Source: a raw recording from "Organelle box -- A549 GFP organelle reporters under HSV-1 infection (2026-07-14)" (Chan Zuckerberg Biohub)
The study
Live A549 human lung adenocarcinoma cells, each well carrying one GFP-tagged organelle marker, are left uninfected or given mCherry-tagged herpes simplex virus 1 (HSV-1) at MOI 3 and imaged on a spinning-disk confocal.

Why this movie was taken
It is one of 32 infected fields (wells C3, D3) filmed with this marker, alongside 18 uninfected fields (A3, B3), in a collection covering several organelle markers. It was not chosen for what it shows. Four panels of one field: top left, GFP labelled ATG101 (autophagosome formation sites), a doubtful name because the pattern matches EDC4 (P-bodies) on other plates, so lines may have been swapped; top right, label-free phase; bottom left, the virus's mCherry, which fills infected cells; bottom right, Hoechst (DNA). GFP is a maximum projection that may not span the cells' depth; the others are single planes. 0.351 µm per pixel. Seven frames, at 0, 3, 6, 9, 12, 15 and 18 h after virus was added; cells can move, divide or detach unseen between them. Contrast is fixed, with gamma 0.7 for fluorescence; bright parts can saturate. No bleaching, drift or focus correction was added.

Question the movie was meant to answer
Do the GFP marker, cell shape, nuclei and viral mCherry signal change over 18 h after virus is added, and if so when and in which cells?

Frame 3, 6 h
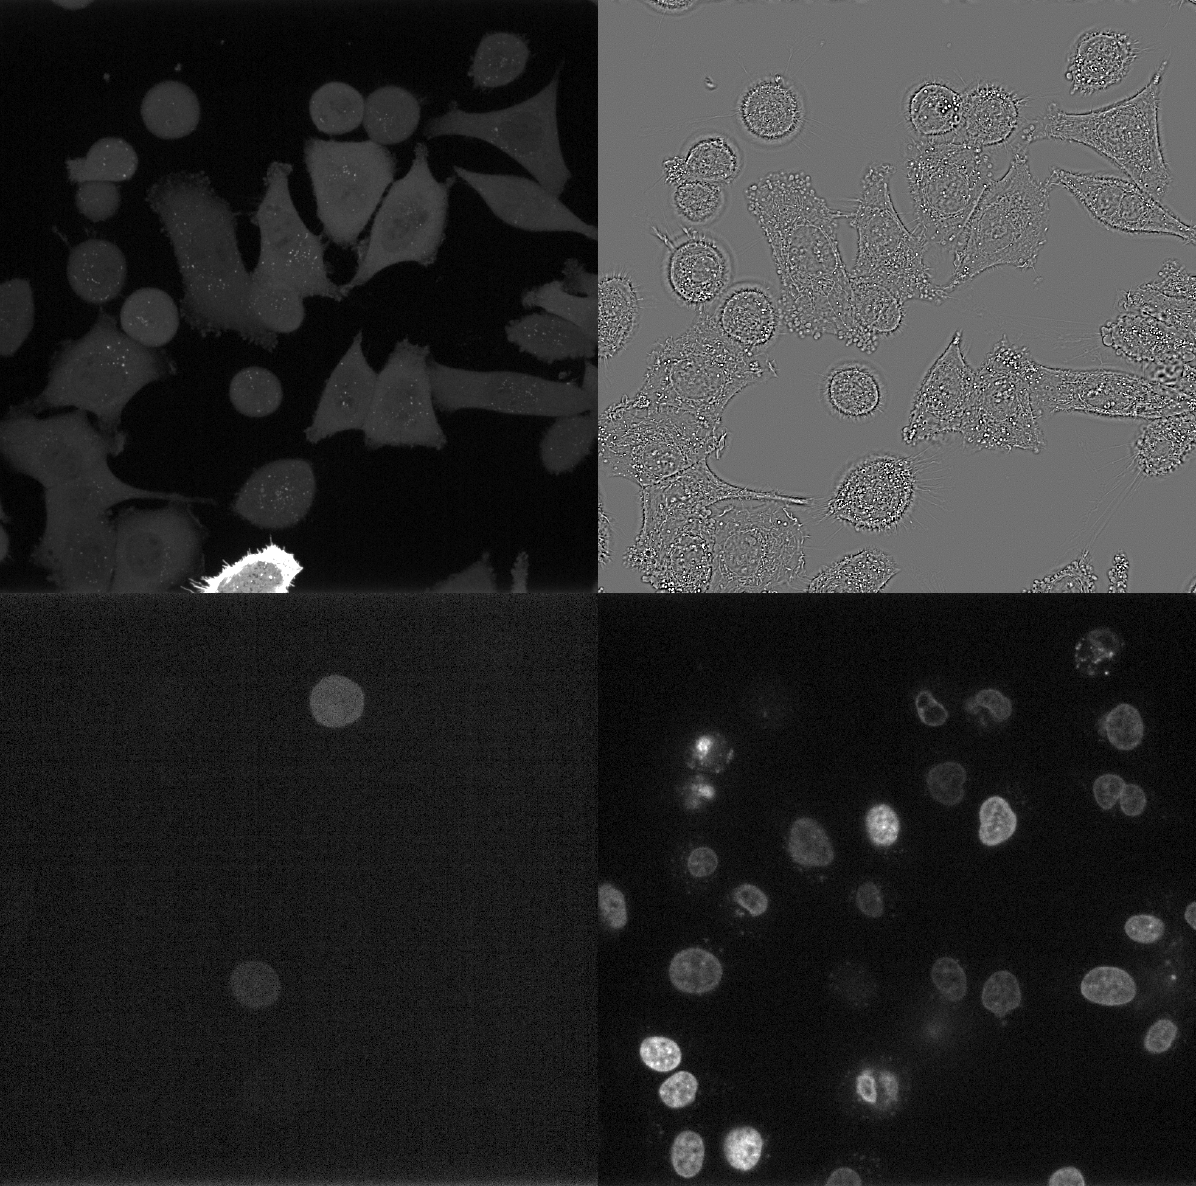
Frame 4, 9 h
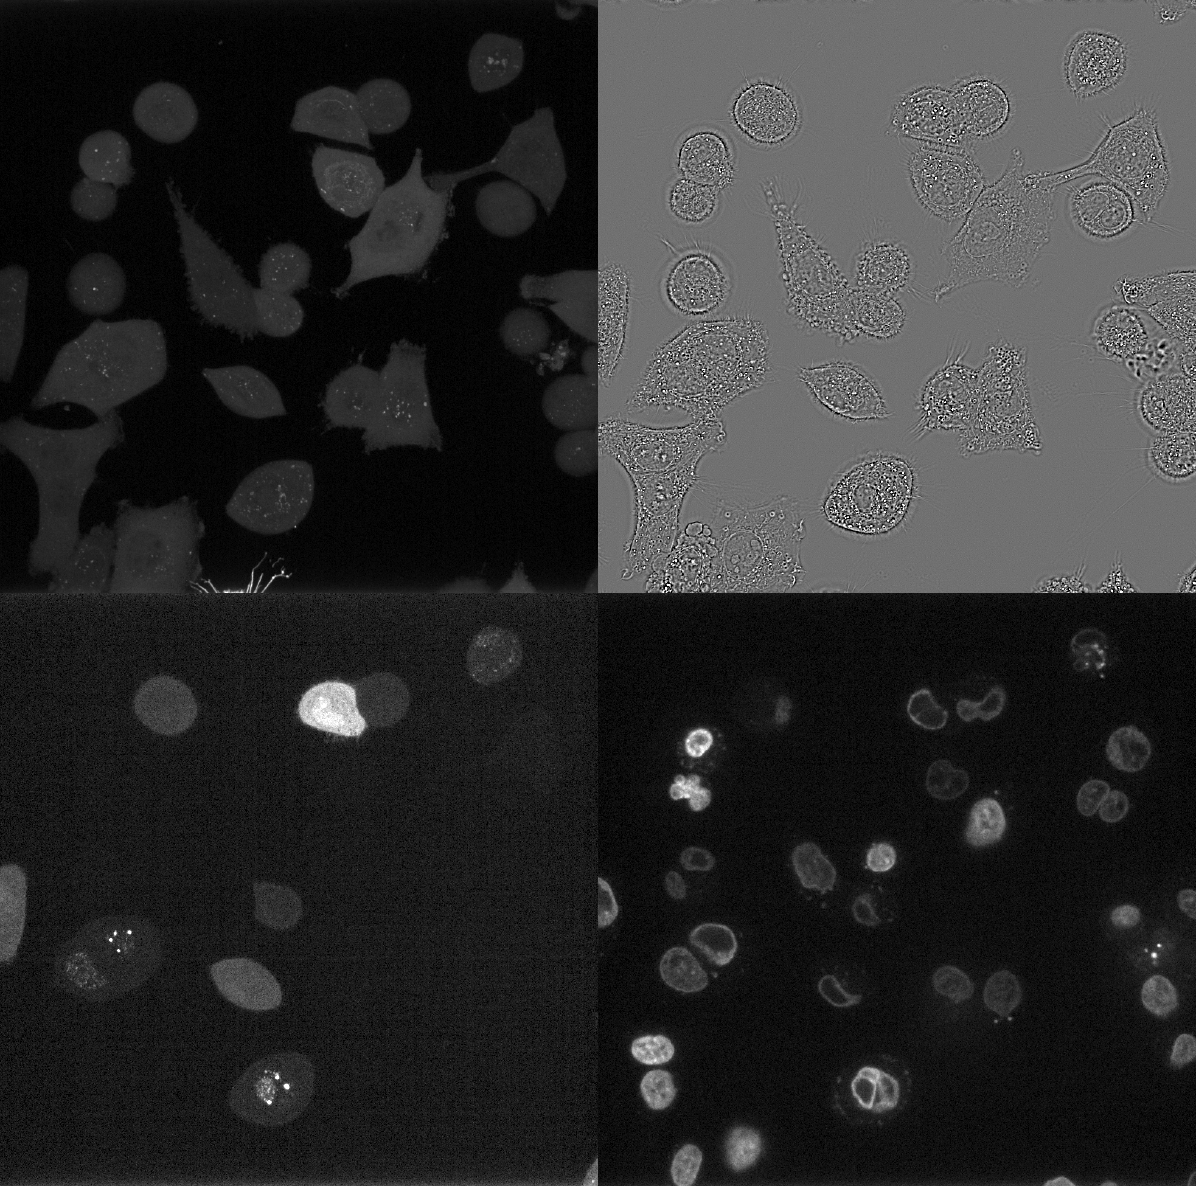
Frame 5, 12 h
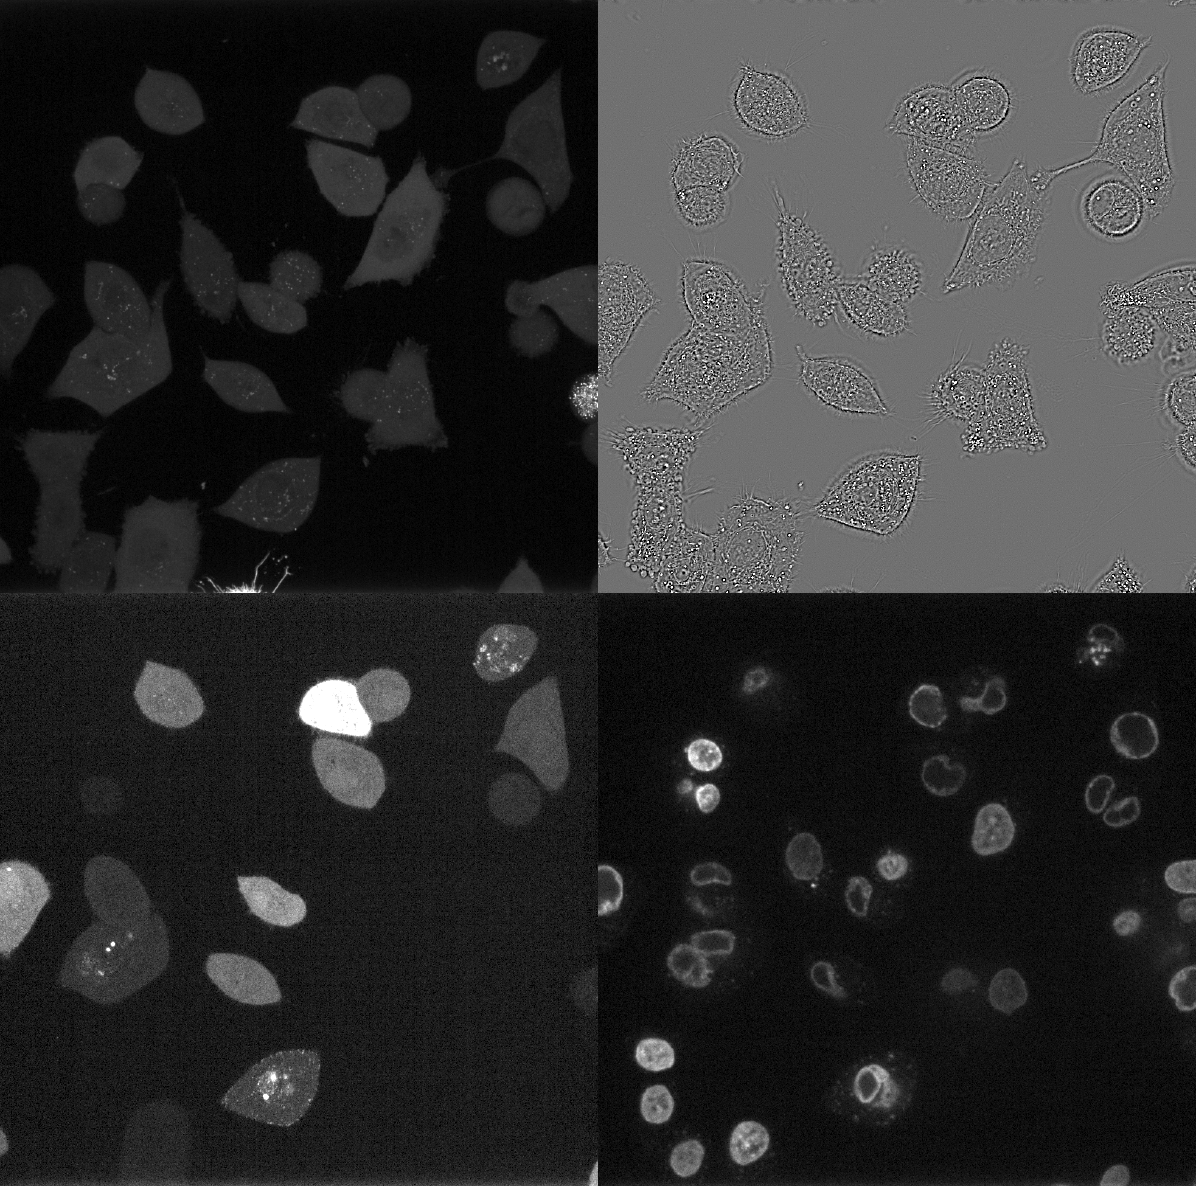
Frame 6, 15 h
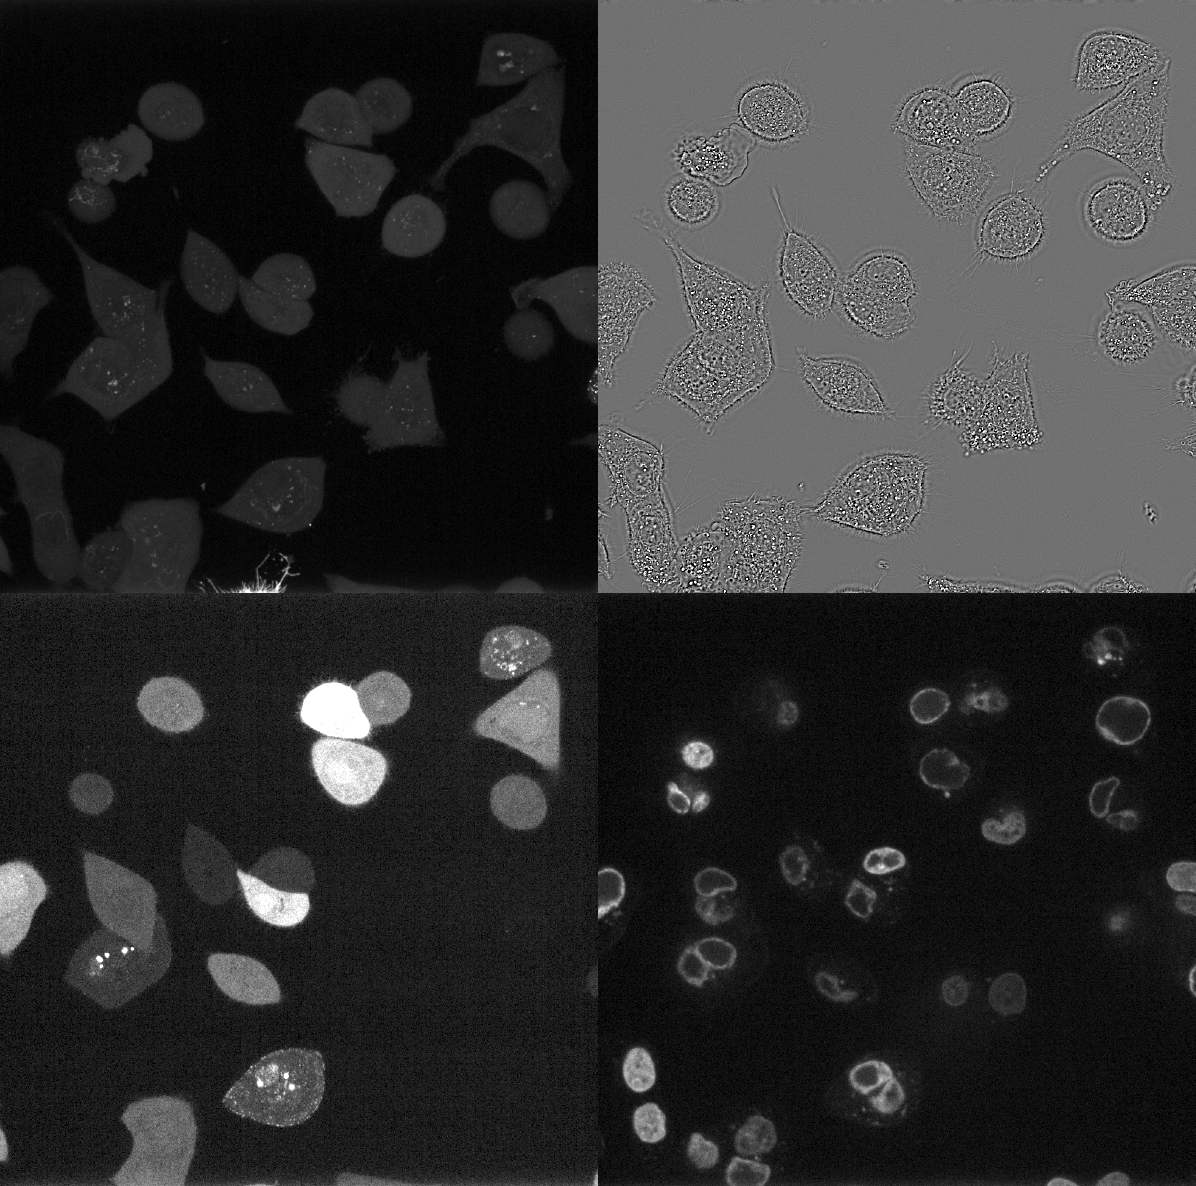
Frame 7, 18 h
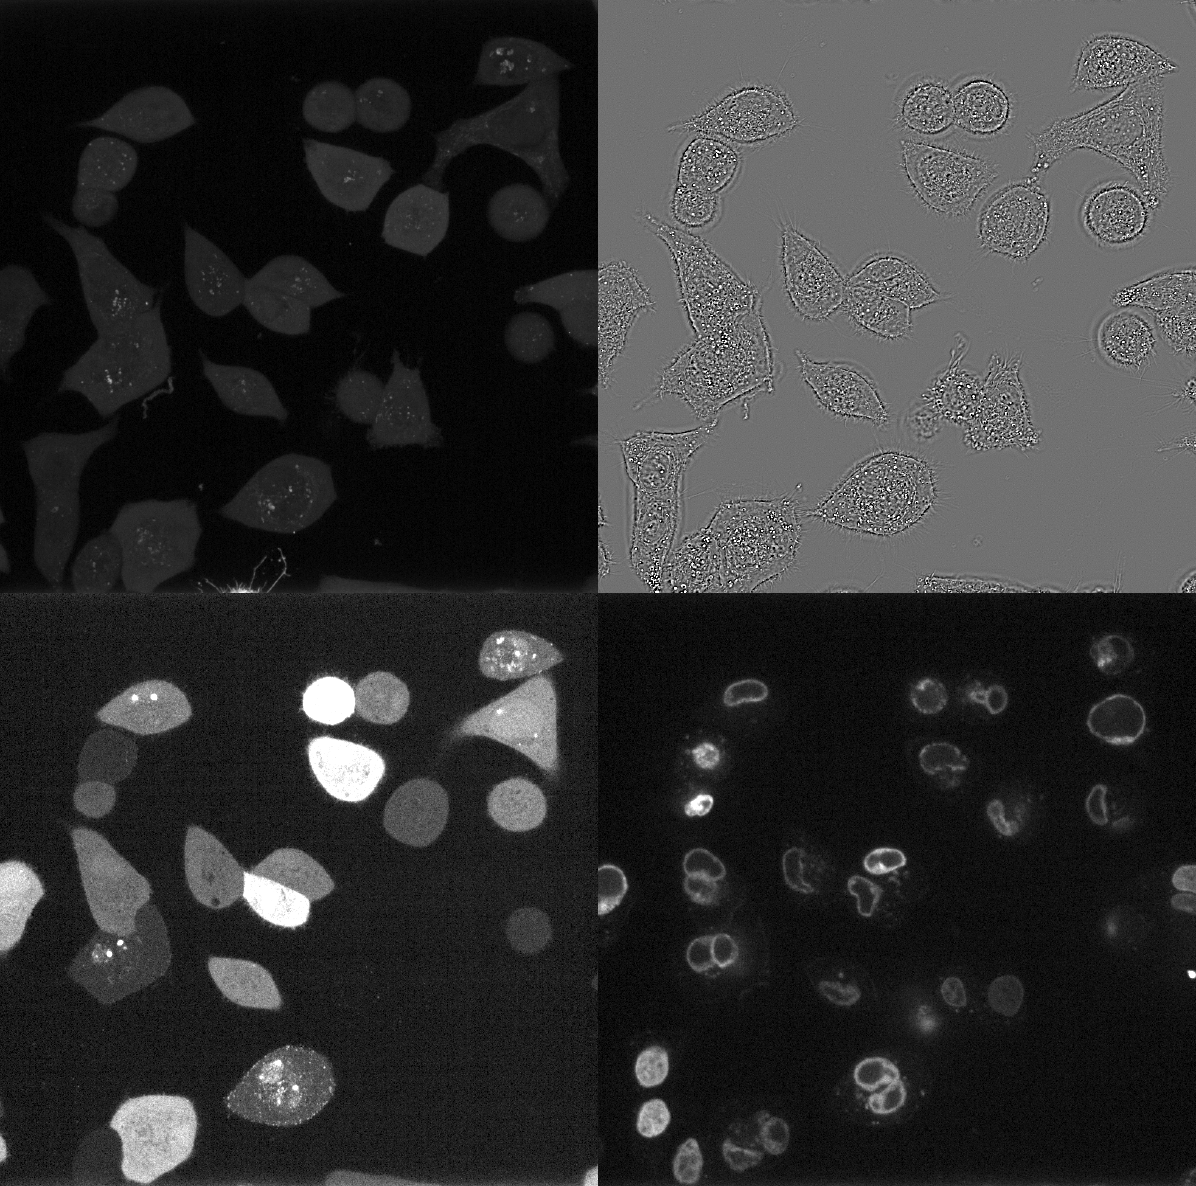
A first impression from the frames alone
Transient perinuclear GFP rings and threads, partly before detectable mCherry. Seen: GFP that was diffuse plus dots gathers into rings, arcs, loops or branching threads around the nucleus. In the cell below the brightest one, the rings are gone by 12 h as mCherry appears. In the irregular upper-left cell, threads give way to dots by 18 h as faint mCherry appears. The notes report the pattern in another infected well but not in the uninfected fields examined. Neither candidate marker is expected to form long perinuclear threads. Inference: infection may briefly recruit the tagged protein to rearranged ER, nuclear-envelope or autophagic membranes, or to filaments, in a narrow window around reporter onset. Rounding under a maximum projection could exaggerate a perinuclear shell, but does not easily explain branching threads.

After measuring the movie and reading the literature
Brief GFP threads around nuclei after herpes virus
In 16 followed cells from four movies of wells given herpes simplex virus, a GFP-tagged protein that is usually diffuse with dots formed rings, arcs or branching threads near the nucleus; two uninfected movies showed none, but what the threads are, and whether infection of that cell causes them, is untested.

Tests I could not run come first. No second organelle marker, z-stack or identity check was available, so what the threads are is untested. No matched round uninfected cells were found. A random sample of 80 nuclei per arm gave 3 against 0 thread cells, which is not significant.

The structures themselves are real. In the main movie a cell with diffuse GFP and dots at 6 h has broken rings around the nucleus at 9 h and dots again at 12 h, when mCherry first appears. At 15 h an upper-left pair shows loops and branching threads; one member is reporter-negative, the other already positive. A narrow cell draws a loop against its nucleus at 15 h and is still reporter-negative at 18 h.

The pattern appeared in 4 of 4 infected fields from two wells and 0 of 2 uninfected fields from two wells. Among the 32 most ridge-rich nuclei per arm, shuffled, I scored 12 infected and no control crops as threads. Frames 1-2 gave no definite case in 24 nuclei per arm and one possible infected case. Implanted threads were mostly visible by eye in control cells, though the automatic detector missed fine ones.

I then followed 16 thread cells. Reporter was undetectable at the first thread frame in 6, first detected there in 4 and already present in 6. Only 2 clearly turned positive afterwards, plus one with an uncertain track; 2 never did while filmed. Of 12 with a later frame, threads were clearly gone in 8; one cell kept them for three frames and three kept remnants. Thus "transient" holds for most, but "a narrow window before the reporter" does not, and direct infection of every thread cell is not shown.

Could the projection make this? It could flatten a shell into a ring, and diffuse GFP fades in infected wells, aiding visibility. It does not readily make branching threads, and median GFP was unchanged when the 9 h ring appeared. It remains a rival at about 10%.

A perinuclear membrane system is the best guess (inference, about 50%). The nearest opened paper reviews LC3B-bearing structures from the nuclear membrane about 8 h after HSV-1. HSV-1 also elongates and branches mitochondria, and STING puts LC3B on perinuclear vesicles without needing the ULK complex. New, as far as my open-access search goes, is only the live thread pattern in this line. The archive's 3D stacks, a marker check and co-imaging of LC3, Golgi, mitochondria and lamin would decide.

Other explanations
1) An LC3-type marker or LC3-like response (nuclear-envelope-derived autophagy, or STING-linked LC3 on perinuclear membranes), about 15%. For: timing and perinuclear position; MAP1LC3B is another line in this experiment. Against: record names ATG101, caption suggests EDC4; STING-linked LC3 lipidation does not need ULK1/2 or FIP200, so ATG101 is not predicted to follow.
2) P-body/EDC4 material along filaments, about 10%. For: caption's note; dots before and after. Against: nothing found in print; smooth arcs look membrane-like (inference).
3) Stress or injury in the infected wells, including bystander cells, about 15%. For: 2 of 16 never reporter-positive; the upper-left cell is blebbed at 15 h; D3_7 A is irregular. Against: those cells still had intact outlines at the next frame.
4) Projection, rounding, folded cytoplasm or fading diffuse GFP revealing old threads, about 10%. For: GFP is a maximum projection; shape changes at several events; diffuse GFP in infected wells halves while controls hold (main 121 to 59). The round-cell control is weak: an automatic search found 0 isolated round control cells, and only a few rounded/blebbed control views were inspected. Against: branching threads, a spread-out thread cell (D3_7 B), rounded infected cells without threads, and unchanged median GFP when the 9 h ring appeared.

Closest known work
Nearest: PMC9655901 (opened, passages). Review: LC3B-bearing four-layered structures formed from the nuclear membrane, accumulating in the cytoplasm about 8 h after HSV-1 (NEDA). Same: virus, autophagy marker, nuclear-membrane relation, approximate time. Different: LC3B; no ATG101 or EDC4 threads in the passages read; Us3 is said to inactivate the ULK1 complex. What is left as new: a line named ATG101 (possibly EDC4) shows live, short-lived rings and branching threads, including in reporter-negative cells.
PMC7716379 (opened, passages): cGAMP/STING puts LC3B on perinuclear single-membrane vesicles without FIP200; foci, not threads, no virus.
PMC9417302 (opened, passages): HSV-1 and cGAMP cause LC3 lipidation; cGAMP route independent of ULK1/2.
PMC11045090 (opened, passages): HSV-1 makes thin, elongated perinuclear mitochondria. PMC9262197 (opened, passages): elongated, branched mitochondria in infection. Both similar in shape; different label and no such transient protein signal reported in the passages read.
PMC13086666 (opened, passages): tubular LC3-positive structures after a chemical.
PMC13544240, PMC12637519 (abstracts only): ATG13:ATG101 on membranes with WIPI2/3. PMC6418312 (abstract only): HCMV and LC3 vesicles at a ring-shaped compartment.

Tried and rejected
Whole-field ridge detector: cell borders dominate; totals do not separate the arms and are often higher in controls. Nucleus-restricted detector: nuclei with at least 20 px occur in both arms (0-4 per infected frame, 0-3 per control frame) because strings of dots are false positives; used only to nominate crops. The narrow main-movie loop scored 0 on it. Random-nucleus comparison not significant (3/80 v 0/80). GFP 99th percentile/median ratio does not separate threads from dots. First spike-in run gave no output. Strict before-onset timing rejected. No matched round uninfected cells. Blinding imperfect: I had seen whole fields, and control background is recognisable; the 12 crops and 16 followed cells overlap, and the 16 were chosen because they have threads, so they give no frequency.

